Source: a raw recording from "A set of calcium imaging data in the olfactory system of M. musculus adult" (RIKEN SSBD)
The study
In vivo two-photon GCaMP imaging of the adult mouse olfactory system (sensory neurons, their axon terminals in glomeruli, and mitral/tufted cells), comparing activity during different nasal airflows and during odors at several dilutions.

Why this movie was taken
It is one of a series pairing odor mixtures with continuous or periodic airflow. Here the odor is amyl acetate + valeraldehyde 'AAval' 1:100000 (proportions unknown) in continuous airflow; these are inferred from file labels, and the odor itself may be pulsed. The signal is thought to come from mitral/tufted cell dendrites in glomeruli (inferred); the GCaMP variant is not recorded. Both panels show the same 509 x 24 µm strip, 0.66 µm per pixel. Top: fluorescence (gray), lightly smoothed. Bottom: dF/F against the mean of 41-46 s, 4 µm blur: black no change, red +30%, yellow +80%, white +150% or more, blue -25%, cyan -50%. There are 188 frames, 0.106 s apart, each the mean of 3 scans, covering 41.0-60.8 s of a 315 s recording. Stimulus times are not recorded; first odor onset, of six, is inferred at about 48 s. No motion or bleaching correction. The recording was not chosen for what it shows and may be uneventful.

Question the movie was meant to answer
Does fluorescence in this strip change around the inferred odor time under continuous airflow, and if so where and when?

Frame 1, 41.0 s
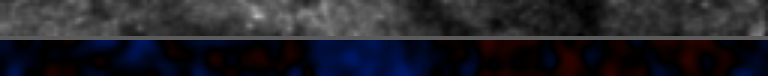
Mitral and tufted cells, the olfactory bulb's output neurons, probably provide the GCaMP signal here, through the dendritic tufts they send into glomeruli. Each glomerulus gathers axons from sensory neurons expressing one odorant receptor type. Those axons release glutamate onto the tufts, while periglomerular and short-axon cells shape the response, largely through inhibition. Depolarisation and spiking let calcium into the dendrites, so GCaMP brightens within a fraction of a second and dims more slowly. In other work, sensory neurons also respond to the mechanical force of airflow, so steady flow may itself set background activity. The experiment asks whether a dilute amyl acetate and valeraldehyde mixture changes the signal on top of that flow.

The tissue is now in its pre-odor state, about 7 s before the inferred onset. Uneven resting fluorescence suggests patches of dendritic neuropil separated by dimmer gaps, perhaps glomerular borders or vessels. One brighter stretch near the middle, roughly 70 µm wide and so about glomerulus-sized, sits modestly below its own 41–46 s average, whereas elsewhere deviations are weak and patchy. Its tufts may be in a lull of ongoing activity, although tissue movement could also lower the signal; one frame cannot decide.

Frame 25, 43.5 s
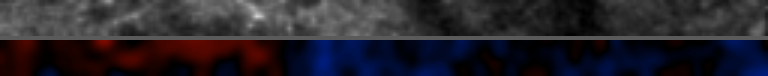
The bulb is still in its pre-odor state, and its glomerular neuropil fluctuates around baseline without settling into a response. The central, roughly glomerulus-sized stretch goes from about 6% below its average to about 10% above it within 0.4 s, is back near baseline 0.2 s later, stays within about 5% until 43.1 s, then dips again at 43.5 s. Neighbouring neuropil on one side rises weakly at 42.7 s, fades, and rises again as the centre dips.

Brief synchronous bursts in tufts sharing a glomerulus could lift the signal this way, perhaps driven by airflow-sensitive input, and the quick fall does not exclude calcium if the GCaMP variant is fast. Small tissue movements are the alternative. The tissue shows no sideways shift, so any such movement would have to be in depth, changing what is in focus. The central dip at 41.0 s was in any case not a sustained lull. Any odor effect must be larger or longer-lasting than these swings.

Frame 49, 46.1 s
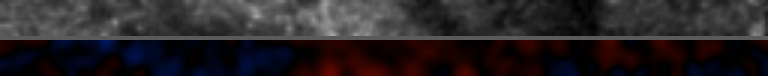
The bulb remains in its pre-odor state about 2 s before the inferred onset, with no neuropil holding a sustained calcium rise. The centre rises weakly at 44.0 s, sits near or slightly below baseline until 45.2 s, then rises weakly again at 45.7–46.1 s. The most marked swing comes at 45.2 s: the brighter neuropil dips while the dimmer tissue on the other side rises over roughly 110 µm, then both reverse within 0.4 s.

That rise spans the dark gap, perhaps a vessel or glomerular border, so a burst confined to one glomerulus's tufts explains it poorly. A thin process leading into the bright spot beside the centre is clear at 43.5 and 45.7 s, when nearby neuropil is raised, but faint at 45.2 s. This strengthens the case for tissue shifting through focus, probably with breathing or pulse, although weak spontaneous activity could be mixed in.

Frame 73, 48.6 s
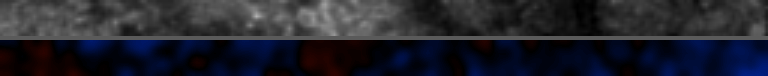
The bulb passes the inferred odor onset without a sustained calcium rise: 0.6 s after it, most of the strip's neuropil lies slightly below baseline, with only a trace of a rise left beside the central edge. The largest swings come before that time. Central neuropil rises by about 10%, slightly more beside its edge, at 47.0–47.1 s and is nearly back to baseline by 47.2 s. Neuropil on the brighter side of the centre, below baseline until then, rises separately by 5–8% across about 180 µm at 47.3–47.6 s, and is back at or below baseline by 47.8 s. A weaker, broad rise at 48.2 s has also mostly gone by 48.6 s.

The central rise is confined to about one glomerulus's width, so a weak spontaneous or airflow-driven burst in its tufts is possible. The later rise spans more than one glomerulus and the thin process beside the centre sharpens with it, which fits tissue moving through focus better. At this dilution, tufts may receive too little sensory input to respond. Equally, odor may not yet have reached the receptors, since the onset is only inferred, so a later response remains possible.

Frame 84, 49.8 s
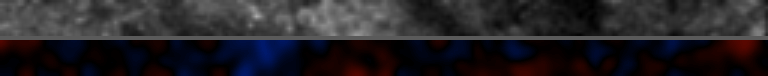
About 1.8 s after the inferred odor onset, the glomerular neuropil still holds no sustained calcium rise. The centre's weak rise strengthens at 48.8 s, then turns into a dip of about 7% by 49.0 s that reaches weakly into the adjoining dim neuropil; clearance of a small calcium rise would not by itself carry the signal below baseline. On the brighter side, neuropil rises more gradually, weakly at 49.0 s and most strongly at 49.4–49.5 s across roughly 120 µm. It fades by 49.6 s and is near or below baseline at 49.8 s, as a weak rise appears at the far end of the strip on the other side.

The build-up on the brighter side could be a brief, weak burst in mitral and tufted dendrites, and a fast GCaMP might decay this quickly. However, the same side made a similar swing at 47.4 s, before the inferred odor, and an oblique process there looks sharper around the peak, so movement through focus remains likelier. A weak or delayed odor response is not excluded.

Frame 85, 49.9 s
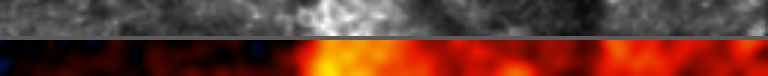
Mitral and tufted dendrites probably now begin a strong, synchronous calcium response, about 1.9 s after the inferred odor onset. Within 0.1 s, the central glomerulus-sized neuropil rises from near baseline to roughly 40–75% above it, averaging about 57%. A weaker rise of about 15–30% extends about 240 µm beyond it, across the dark gap into the neuropil at the far end, while the side that swung at 49.4 s stays within about 5% of baseline.

The same fine spots brighten in place, and on the active side the rise drops from about 70% to 20% over some 20 µm, so calcium entry explains this far better than tissue movement. That edge probably marks a glomerular border, since ring-shaped profiles there, about 15 µm across, look like juxtaglomerular cell bodies with unlabelled nuclei. Odor-driven glutamate release onto several glomeruli sharing sensitivity to the mixture could produce such joint recruitment, with the centre driven hardest. The gap's rise may include out-of-focus dendrites or scattered light over a low baseline. A spontaneous or airflow-driven burst remains possible until its duration is known.

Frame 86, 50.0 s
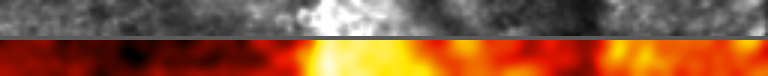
The mitral and tufted dendrites keep gaining calcium, so the response that began at 49.9 s is still building and is not a one-frame flash. In the central glomerulus-sized neuropil, the signal climbs within 0.1 s from roughly 57% above baseline to about 100%, and well past that beside the sharp edge. Calcium entry must still outpace clearance, probably because sensory axons keep releasing glutamate while the tufts excite one another within the glomerulus.

Neuropil at the far end also strengthens, to about 50% on average, so a second glomerulus is probably recruited in step but less strongly. The darkest part of the gap rises together with its neighbours but reaches only about 20%, as expected if few dendrites lie there.

The previously quiet side now rises too, in two places: by about 20% next to the edge and about 15% in its outermost 60 µm, with less change between them. Scattered light or spread of the central dendrites could explain the part beside the edge, but not the separate outer patch, which suggests weakly driven tufts of another glomerulus. The timing favours odor, but spontaneous or airflow-driven activity is not excluded.

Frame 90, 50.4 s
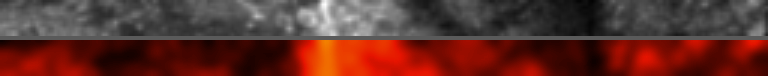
The mitral and tufted dendrites reach peak calcium at about 50.1 s, then calcium clearance probably overtakes entry. The central glomerulus-sized neuropil averages about 120% above baseline, reaching about 150% beside the sharp edge, and still holds about 90% at 50.2 s. It then falls steeply to roughly 35% by 50.4 s, with the edge still near 50%. Far-end neuropil peaks at nearly 60% and declines in step.

The opposite side's outermost 60 µm also takes part, about 0.1 s later: it peaks near 30% at 50.2 s and falls to about 15% by 50.4 s, while the tissue between 65 and 110 µm from that end changes by only about 10%. Light scattered from the centre would not arrive late or skip the tissue between, so another glomerulus's tufts are probably driven more weakly and slowly.

This shared decline suggests that a common excitatory drive has weakened or ended, perhaps as sensory axons release less glutamate or as periglomerular inhibition cuts the burst short. Movement through focus could steepen the fall, but the fine spots stay in place. The response is thus a burst of about half a second so far, not a plateau; spontaneous or airflow-driven origins remain possible.

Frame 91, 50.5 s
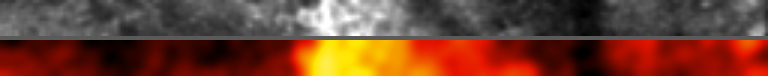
The mitral and tufted dendrites in the central glomerulus-sized neuropil probably take up calcium again, in a second surge about 0.6 s after the first began. Within 0.1 s they climb from roughly 35–45% above baseline to 70–85%, highest beside the sharp edge, and the same fine spots brighten in place. The common drive therefore probably weakened only briefly and has returned.

This surge starts more selectively. Adjoining dim neuropil rises to roughly 30%, but most of the far end is still near 20%, with only its outermost patch clearly stronger, and the opposite side stays weak. The far-end tufts may therefore receive less input or stronger inhibition this time.

Repeated bursts could come from breathing-linked drive, despite steady airflow, from an odor stream that is itself pulsed, or from intrinsic bursting of external tufted cells. A focus shift could have deepened the 50.4 s trough. Two surges do not yet establish a rhythm or an odor origin.

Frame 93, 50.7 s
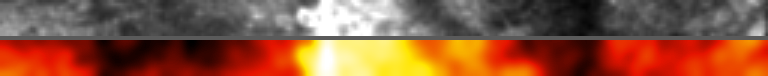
The mitral and tufted dendrites drive the second surge nearly as high as the first. The central glomerulus-sized neuropil reaches about 110% above baseline by 50.6 s, close to 150% beside the sharp edge, and holds there at 50.7 s. Calcium entry therefore probably still matches clearance, although a near-saturated indicator could also flatten the rise.

Adjoining dim neuropil reaches just over 50%, but the far end rises more slowly and only to about 30%, half its first peak of nearly 60%; its outermost patch does better, at about 45%. The second surge is therefore more selective as well as slower there. Far-end tufts may receive less glutamate on the second drive, or be held down by inhibition recruited by the first.

On the opposite side, the outermost 60 µm climbs from about 13% to 30%, matching its first peak and again trailing the centre slightly. Tissue beside the edge rises to about 30%, tapering to under 10% between 65 and 110 µm from that end. That quiet stretch argues against light scattered from the centre and suggests that another glomerulus's tufts are weakly driven. Its rise is several times larger than any swing it made before the odor, so movement is an unlikely cause. Input shared among glomeruli, then regained, fits odor but does not prove it.

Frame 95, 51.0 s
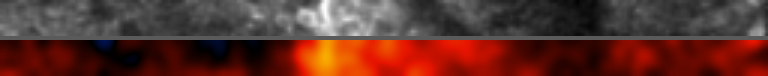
The mitral and tufted dendrites have passed the peak of their second surge, and calcium clearance probably now outpaces entry. The central glomerulus-sized neuropil drops from about 110% above baseline at 50.7 s to roughly 75% at 50.8 s and 40% at 51.0 s. The part beside the sharp edge stays highest, near 55–60%. It loses signal in nearly the same proportion as its neighbours, so it was probably driven harder and not cleared much more slowly.

The far end and the opposite side's outermost patch fade together with the centre, to about 15–20% and 10%. This shared timing fits common input that weakens everywhere at once.

The two peaks lie about 0.6 s apart, or 1.7 Hz, somewhat slower than the 2–4 Hz breathing reported in anaesthetised rodents (PMC7378796). Breathing-linked drive is therefore possible despite steady airflow, but odor or air reaching the nose in pulses would serve equally well, and two cycles are too few to establish a rhythm. The centre is still well above baseline and still falling.

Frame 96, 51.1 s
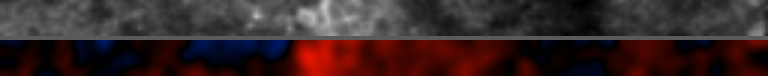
The mitral and tufted dendrites keep losing calcium after the second surge, with clearance outpacing entry across the strip. Within 0.1 s, the tufts beside the sharp edge fall from about 55–60% above baseline to about 25%, and the rest of the central neuropil drops to roughly 10–20%. The far end is close to baseline. The centre is now below its 50.4 s trough, so drive probably weakens more fully than between the surges.

Neuropil just across the sharp edge dips slightly below baseline in places. Lateral inhibition from periglomerular or short-axon cells could do this, but similar dips occurred before the inferred odor. The spot beside the centre also looks more distinct, so a small focus shift may contribute to the dip and steepen the fall. Whether a third surge follows will test the breathing-linked idea.

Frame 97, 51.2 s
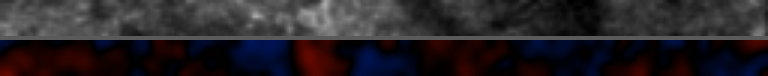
The mitral and tufted dendrites have almost finished clearing the second surge's calcium, about 0.7 s after it began. The tufts beside the sharp edge fall from about 25% to 8% above baseline. Together with the drop from 55% at 51.0 s, this is a loss of more than half every 0.1 s, steepening slightly as it nears baseline. That suggests mainly clearance with little new entry, and a rapid GCaMP variant, although a focus shift or a pause in resting activity could add to the late fall.

The rest of the central neuropil is near baseline, with one patch about 10% below it, and the far end is also near baseline. Post-burst inhibition could silence resting activity in that patch, but the dip is no larger than the swings before the inferred odor.

If surges recurred at the spacing of the first two, a third should have begun at about 51.1 s. None is visible yet, which mildly weakens a strict breathing-linked rhythm, though a later or weaker surge remains possible.

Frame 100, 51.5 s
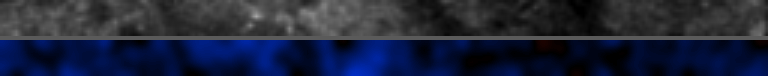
The mitral and tufted dendrites, having cleared the second surge, now probably sink below their pre-odor calcium level instead of starting a third. The central neuropil leads, averaging about 10% below baseline by 51.3 s and more in its deepest patch, while the tufts beside the sharp edge pass just below baseline as their last excess clears. The opposite side's outer tissue, still slightly raised at 51.3 s, follows to about 7% below by 51.5 s, when nearly the whole strip is low; the far end dips more weakly.

This undershoot reaches tissue the surges barely engaged, so fatigue of the central tufts alone would not explain it. Broad inhibition through short-axon and periglomerular cells, or reduced sensory input, could silence the resting activity that contributes to baseline. A focus shift could also lower much of the strip, although the fine spots remain recognisable; bleaching should be more gradual.

A third surge at the earlier spacing is now about 0.4 s overdue, which further weakens a strict 0.6 s breathing-linked rhythm.

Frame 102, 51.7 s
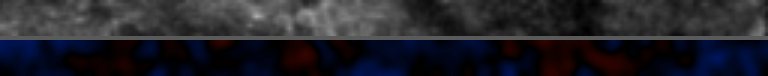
The mitral and tufted dendrites recover from the undershoot and return to near their pre-odor calcium level, without starting a clear third surge. The central neuropil and the dim tissue beyond it begin to recover by 51.6 s, while part of the opposite side stays roughly 6–8% below baseline and recovers only by 51.7 s. The outermost far end remains slightly low.

The whole dip lasts only about 0.4 s in the centre, and its recovery argues against bleaching or lasting fatigue of the tufts. Averaged over the strip it reached almost 6% below baseline, about twice the deepest dip before the odor, and it touched every region at once, whereas earlier swings stayed within one region or another. Brief inhibition from periglomerular and short-axon cells, or a short loss of sensory input, that has now lifted is therefore plausible. A larger movement through focus would also lower the strip together, so the inhibitory reading should be held loosely.

The scattered rises at 51.7 s, about 5–10% and partly in the dark gap, are too weak to count as renewed drive.

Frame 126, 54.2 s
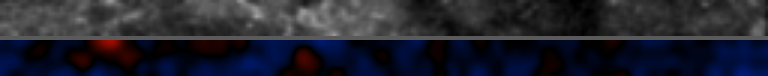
The mitral and tufted dendrites stay near or slightly below their pre-odor calcium level for about 2.5 s, with no third surge. Central neuropil averages about 4% below baseline, swinging between a few percent above and 8% below, and the outermost far end averages about 5% low. The strong response was therefore just that pair, and a sustained 0.6 s rhythm is ruled out at surge size. The odor may have ended, sensory neurons may have adapted, or glomerular inhibition may be holding the tufts down.

The mild, broad deficit could reflect reduced resting activity, but slow focus drift or bleaching fits too. A small patch on the ring-shaped cell bodies at the sharp edge is raised by 5–10% on and off, too weak and small to show residual calcium in the tufts. On the opposite side, neuropil rises by about 5% across some 100 µm at 53.9–54.1 s, and at 54.1–54.2 s its last bright patch, about 20 µm wide, reaches about 20%. The same patch brightened with the 49.4 s swing, so this is probably another swing through focus and not a new glomerular burst.

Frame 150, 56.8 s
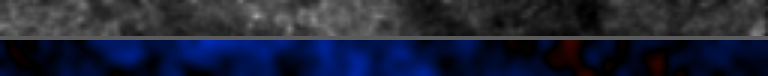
The mitral and tufted dendrites stay quiet, with no third surge by 56.8 s, more than 5 s after the second had cleared. Central neuropil moves between near baseline and about 10% below it. On the opposite side, the neuropil dips roughly 8–10% at 54.6, 55.6 and 56.6–56.8 s and largely recovers in between. Recovery about once a second argues against bleaching or steadily deepening inhibition as the whole cause; small movements through focus, perhaps paced by the animal's own slow breathing, fit better, although reduced resting activity could contribute.

The dip at 55.6 s lowers the whole strip about as far as the undershoot at 51.5 s did, yet no burst precedes it. That weakens the case that the undershoot needed inhibition triggered by the surges, although the strip was already a few percent low here.

The local rise seen on the opposite side at 54.2 s is gone by 54.3 s, so it was not sustained recruitment of those tufts. The small raised patch near the sharp edge is faint and irregular, while the tissue as a whole does not shift sideways, so it carries no clear calcium signal. The paired surges thus remain the only strong response, probably because odor drive ended or adapted.

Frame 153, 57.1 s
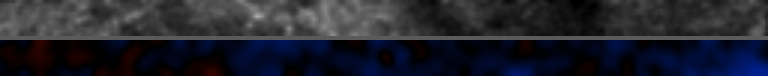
The mitral and tufted dendrites remain without a third surge, and the latest dip on the opposite side reverses within about 0.3 s. Its neuropil climbs from roughly 10–15% below the pre-odor level at 56.8 s to near baseline, with patches about 5% above it by 57.1 s, while most of the central neuropil recovers only to around 5% below. Over the last 0.1 s the outermost far end instead sinks to about 10–15% below.

An oblique process on the opposite side becomes distinct at 57.1 s as the tissue around it recovers, much as it looked sharper during the 49.4 s swing. Together with the opposing change at the far end, this suggests the tissue tilts or shifts slightly through focus, probably with breathing or pulse. Resting activity returning on one side could add to it, but nothing here resembles the shared recruitment of the two surges.

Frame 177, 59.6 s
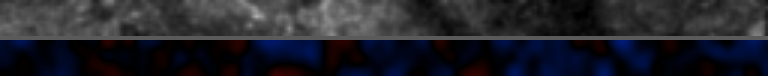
The mitral and tufted dendrites still show no third surge, but the central neuropil swings as a unit. It dips to roughly 8–10% below its pre-odor level at 57.5 and 58.4 s, recovering to near baseline in between. It then rises to about 4% above by 58.8 s and is 2–4% below by 59.0–59.2 s.

The 58.8 s rise starts near the sharp edge and extends weakly into the adjoining dim neuropil, part of the territory the surges engaged. A weak burst in those tufts is therefore possible, perhaps from residual odor or airflow-driven input. However, from trough to peak it is only about a tenth the size of the surges, the far end does not join, and the opposite side is about 5% low at the same time. Movement through focus fits this at least as well. The opposite side's own largest dip, about 10%, follows at 59.3 s, when the centre is only about 4% low.

The centre's brief return above baseline does not lift its average, which remains about 5% below the pre-odor level, so slow bleaching, focus drift or lower resting activity could all underlie the mild deficit. By 59.6 s only weak, scattered deviations remain.

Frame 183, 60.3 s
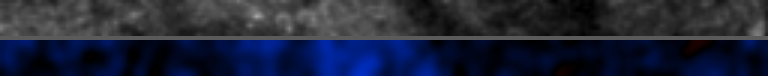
The mitral and tufted dendrites in the central neuropil sink below their pre-odor calcium level again, with no third surge. From near baseline at 59.7 s, the decline starts in one patch at 59.8 s, spreads across the central neuropil from 59.9 s and reaches about 12% below on average by 60.3 s, more in its deepest patch. The opposite side rises weakly in patches at 59.9–60.0 s before joining at about 4–9% below, while the far end stays close to baseline.

A pause in resting activity, through weaker sensory input or periglomerular inhibition, could let calcium fall over this half second. However, the bright sharp edge and the thin process leading to the spot beside the centre also become fainter, so slow movement through focus fits at least as well.

In the centre this dip is about as deep as the 51.5 s undershoot but follows no strong burst, which argues against needing inhibition triggered by the surges there. The comparison is loose, because the centre now starts about 5% lower.

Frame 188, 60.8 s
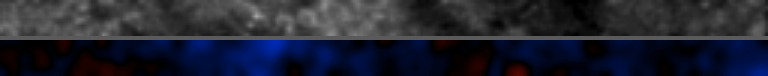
The mitral and tufted dendrites in the central neuropil end the record near their pre-odor calcium level, still without a third surge. They stay roughly 10–13% below it from 60.4 to 60.7 s, then recover to about 3% below within 0.1 s, while the edge and the tissue just across it remain about 7–9% low. Neuropil bordering the far side of the dark gap rises by only about 5% around 60.5 s and fades, as the outermost far end sinks. A return of resting activity could lift the centre, but these small, unlinked changes also fit movement through focus.

Across the record, the paired surges from 49.9 to about 51.2 s, strongest in the centre and weaker at the far end and the opposite side's outermost patch, are the only clear calcium response. Their start about 1.9 s after the inferred onset fits odor-driven input shared by several glomeruli. In two companion recordings of the series with periodic airflow, the same strip gives a matching pair from about 49.0 s, so a chance spontaneous burst is unlikely. Without stimulus times or an odor-free recording, a change of airflow accompanying the odor cannot be excluded.

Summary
Olfactory sensory axons excite mitral and tufted dendrites within glomeruli, where periglomerular and short-axon cells restrain them. GCaMP, probably in those dendrites, reports the resulting calcium entry. From 41.0 to 49.8 s the neuropil showed only weak, reversing swings of about 5–15%. The centre and its two flanks varied nearly independently, with no sideways shift. On the brighter flank the pattern fits movement in depth; in the centre it resembles the later response, so weak calcium activity may contribute.

At 49.9 s central, glomerulus-sized neuropil jumped to about 57% above baseline, with weaker recruitment across the dark gap to the far end. Calcium peaked near 120% at 50.1 s, fell to about 35% by 50.4 s, then surged again from 50.5 s to about 110%. Beside a sharp edge both surges reached about 150%. The signal was nearly cleared by 51.2 s. Shared timing suggests common input, probably from sensory axons, that weakened and returned.

A brief undershoot followed at 51.3–51.5 s, twice as deep across the strip as any pre-odor dip. No third surge appeared by 60.8 s. A similar strip-wide dip at 55.6 s followed no burst, so inhibition need not explain the undershoot. The centre stayed about 5% low on average.

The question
The movie answers this largely. Fluorescence clearly changes after the inferred odor time: two surges run from 49.9 to about 51.2 s, starting about 1.9 s after 48 s. They are strongest in the central neuropil. The far end reaches nearly 60% in the first and about 30% in the second; the opposite side's outermost 60 µm reaches about 30% in both, about 0.1 s after the centre. The frames from 49.8 to 51.2 s show this. Their size and in-place brightening favour calcium over movement. Two recordings of the same strip with periodic airflow show the same pair from about 49.0 s, which makes an odor-linked stimulus the likely cause. It is not proven, because stimulus times are unrecorded, only one inferred presentation is covered, and no odor-free recording is available.

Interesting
1. Calcium surged twice, 0.6 s apart, despite continuous airflow. In the two periodic-airflow recordings the pair has the same spacing, matching the 0.6 s artificial sniff that also modulates their resting signal; here no such rhythm stands out at rest, and the pair starts about 0.85 s later. Odor or air arriving in pulses, breathing-linked drive or intrinsic bursting of external tufted cells could do this. I am confident of the pair, not its cause. Recording respiration, airflow and odor concentration at the nose, then repeating with glutamate receptors blocked, would help separate these.

2. The response fell from about 145% to 45% over 20 µm at the sharp edge, tapered to about 10% in a quiet stretch, then returned in the outermost patch. That patch trailed the centre, and in the companion recordings it reached about 40% in one and only 12% in the other while the centre stayed equally strong. Separate glomeruli with different odor sensitivity could produce this. Confidence is moderate; a wider field with a glomerular marker and single-component odors would test it.

3. After the second surge, signal beside the edge fell from 55% to 24% to 8% in successive 0.1 s steps (51.0–51.2 s). This could mean a fast GCaMP and abrupt loss of drive, perhaps aided by inhibition, or partly a focus shift. Confidence is low. A calcium-insensitive second fluorophore would expose movement; identifying the variant and blocking GABA receptors would test the rest.

